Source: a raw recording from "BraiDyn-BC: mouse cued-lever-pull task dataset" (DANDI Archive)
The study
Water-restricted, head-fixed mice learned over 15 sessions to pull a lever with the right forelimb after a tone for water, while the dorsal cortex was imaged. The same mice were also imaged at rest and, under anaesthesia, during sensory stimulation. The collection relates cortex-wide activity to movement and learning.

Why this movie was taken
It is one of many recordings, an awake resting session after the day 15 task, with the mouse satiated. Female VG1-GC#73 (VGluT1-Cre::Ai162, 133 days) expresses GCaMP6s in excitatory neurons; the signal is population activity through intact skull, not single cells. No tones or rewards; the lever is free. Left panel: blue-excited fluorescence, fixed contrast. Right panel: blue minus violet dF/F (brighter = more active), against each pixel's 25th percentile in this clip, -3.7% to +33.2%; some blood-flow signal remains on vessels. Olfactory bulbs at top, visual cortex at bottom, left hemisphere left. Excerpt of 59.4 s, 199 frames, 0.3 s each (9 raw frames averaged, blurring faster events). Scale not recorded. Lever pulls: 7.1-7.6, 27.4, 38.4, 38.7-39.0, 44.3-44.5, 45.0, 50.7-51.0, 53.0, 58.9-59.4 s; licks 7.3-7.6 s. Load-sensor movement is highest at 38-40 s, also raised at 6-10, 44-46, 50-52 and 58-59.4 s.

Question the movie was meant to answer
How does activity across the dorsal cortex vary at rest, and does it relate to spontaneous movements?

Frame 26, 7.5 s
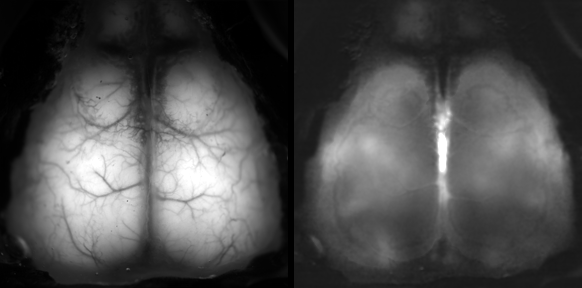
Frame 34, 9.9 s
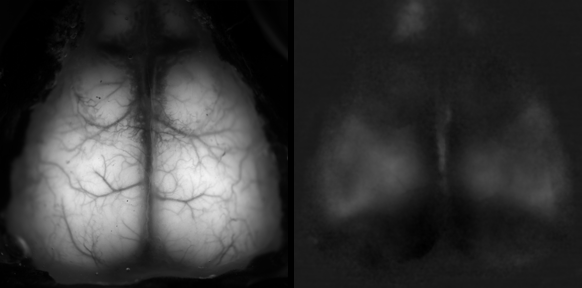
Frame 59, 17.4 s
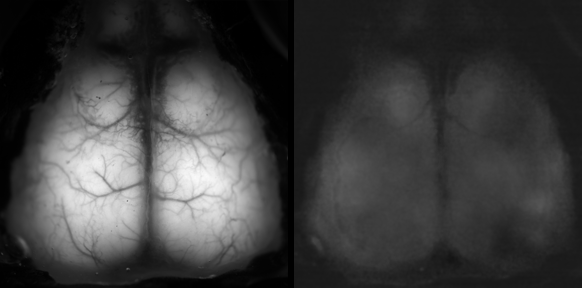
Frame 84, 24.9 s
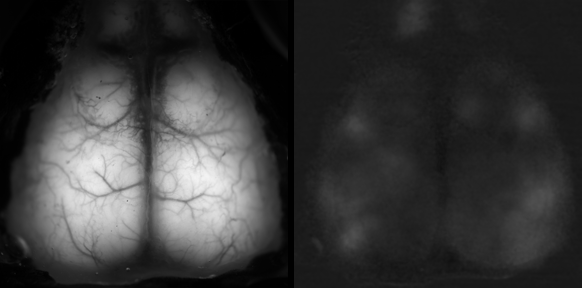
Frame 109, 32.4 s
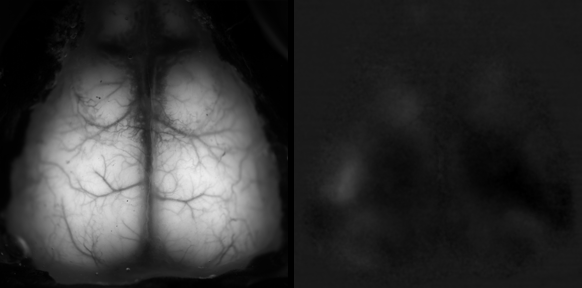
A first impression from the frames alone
One-sided paired frontal and lateral foci, seen in mirror image on the two sides. Seen: at 4.8 s a compact right frontal focus and a right lateral focus appear together while the left hemisphere stays quiet. At 32.4 s a narrow oblique left lateral focus appears with a weaker left frontal focus while right somatosensory cortex is dark. No pull, lick or flagged movement is logged at either time. The notes list the 4.8 s foci and the 32.4 s lateral focus separately but do not link them. At 21.9 s a bilateral frontal state also has a much stronger right lateral focus. Established: whisker somatosensory cortex projects strongly to whisker motor cortex on the same side. Inference: these may be brief one-sided sensorimotor events, from single-sided whisker contact or spontaneous reactivation, within an otherwise bilateral resting repertoire. Only two clear examples are seen.

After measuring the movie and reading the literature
Same-side sensory and frontal areas brighten together
In 5 of 6 movies from 3 of 4 mice, when a side area of one hemisphere was more active than its twin, a frontal area of that hemisphere tended to be more active too, as known same-side wiring predicts; pairs with the other hemisphere truly quiet were rare and seen in one mouse only.

Three tests that the whisker interpretation needs could not be run: a whisker map in this mouse, whisker or face video, and 30 Hz timing. The area names and cause are therefore inferences.

What is seen is narrower than the first reading and more regular. At 4.8 s right lateral and frontal foci brighten (+4.7%, +3.8%) while their left partners do not (+0.4%, +0.1%), also in raw blue. The 32.4 s pair is real but lies between bilateral frames, with part of the contrast coming from a fall on the right. The foci are not exact mirror images. By a strict rule, such pairs occur five times in six movies, all in one mouse; crossed pairs occur in none. Most imbalance is unequal bilateral activity.

Beneath the rare events is a rule. Lateral left-right difference goes with frontal difference on the same side in 5 of 6 movies and 3 of 4 mice (r 0.62-0.86), and in raw blue in the same five (0.53-0.79). In those five the frontal patch beats 95-100% of equally distant pixels. Front-lateral and back-medial seeds prefer different frontal partners in the same five, though I chose the patches after seeing the maps. The exception is an early task movie of a fourth mouse, which fails on pairing (0.09) and on topography (0.01); one animal cannot say whether task, mouse or preparation is responsible.

Could the processing produce it? Nine-frame averaging can make successive foci look simultaneous, so it limits timing, but cannot create same-side selectivity. Violet subtraction did not: raw blue shows it. The percentile baseline mainly shifts and scales each pixel. The view is direct, not a projection through depth, but scattered light blurs borders. Excerpts are one minute per recording, so rates are not session rates, and absence of strict pairs in three mice is weak evidence.

Other results are unfavourable or neutral. Imbalance does not follow the load sensor. A frontal-earlier lean appears in the two rest movies of the first mouse but not in the other three positive ones, and gives no support to a sensory-first account.

The nearest opened paper, PMC11469677, shows by tracing and stimulation that lateral whisker somatosensory cortex signals to more anterior motor cortex. PMC4909937 shows barrel-motor coupling on the same side in awake mice. What remains new is only that resting hemispheric imbalance carries this layout. The source text read does not report it. The deciding test is atlas regions at 30 Hz, aligned to right-face video for left-hemisphere events.

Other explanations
1. One-sided whisker contact or facial movement triggers the events (about 45%; a trigger for the network account, not an alternative to it). For: same-side sensory-motor pairing. Against: no link to body load, an insensitive test. Needs face video; the authors' covers the right face.
2. Spontaneous reactivation without movement (about 35%): not separable here.
3. Common thalamic or other subcortical drive rather than cortical spread (about 25%, overlaps 1 and 2): peak at zero lag in 0.3 s bins in the 5 positive movies does not discriminate. The cross-correlation leans to frontal-earlier in main and rest day 7 (skew 0.12, CI 0.02-0.20; 0.11, CI 0.03-0.21), both one mouse, but not in the other three positive movies (0.03, -0.03, 0.07, CIs include 0). It also leans so in the negative movie, so no lead is claimed; a lateral-first account gets no support.
4. Whole-hemisphere change, illumination, motion or blood flow (about 4%): raw blue agrees, but raw blue also contains blood signals; hindlimb r 0.18-0.34 and visual r 0.09-0.33 are lower than frontal in the five positive movies, though sometimes above null.
5. Chance (<2% for the rule; not excluded for any single event): see a check.
6. For 32.4 s only: unequal decay of a bilateral event (about 50%).

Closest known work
NEAREST: PMC11469677 (opened). Axon tracing plus optogenetic stimulation with wide-field imaging: more lateral whisker somatosensory sites signal to more anterior motor cortex. Same: paired areas and an ordered shift. Differs: stimulated activity; ours is spontaneous, seen as hemispheric imbalance.
PMC4909937 (opened): awake GCaMP6 seed maps; Fig. 6c caption reports remote ipsilateral islands in motor cortex for barrel seeds. Same: same-side barrel-motor coupling. Differs: time-averaged maps, some with water reward.
PMC5328594 (opened): barrel neuron spikes accompany barrel and motor signals in both hemispheres; thalamic neurons accompany unilateral or bilateral signals. Differs: spike-triggered averages.
PMC10645427 (opened): passages read show no one-sided pairs.
PMC6608481 and PMC3928052 could not be opened; the first is cited by the source paper, the second was a guessed id. Mohajerani 2013 and Ferezou 2007 are known only from citations in checks.
LEFT AS NEW: only that the resting left-right difference itself shows this known layout.

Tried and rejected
Withdrawn: my first-draft claim that activity changes side within 0.3 s at 4.5-4.8 s. The two frames involve different lateral positions, and a fixed-region test found 0 one-frame switches in 6 movies. Withdrawn: 'no lead seen'; a small frontal-earlier lean exists in one mouse. Exact mirror image: rejected. Chance, motion, clipping and violet subtraction: rejected for the rule. Distance or whole-hemisphere effect: insufficient alone. Flagged frames drive the correlation: rejected. Link to load sensor: not found, coarse test. A check uses square regions, so counts differ slightly from a check (e.g. 12 vs 14 episodes in mouse #109). Ten word-based searches found no paper on one-sided resting pairs.

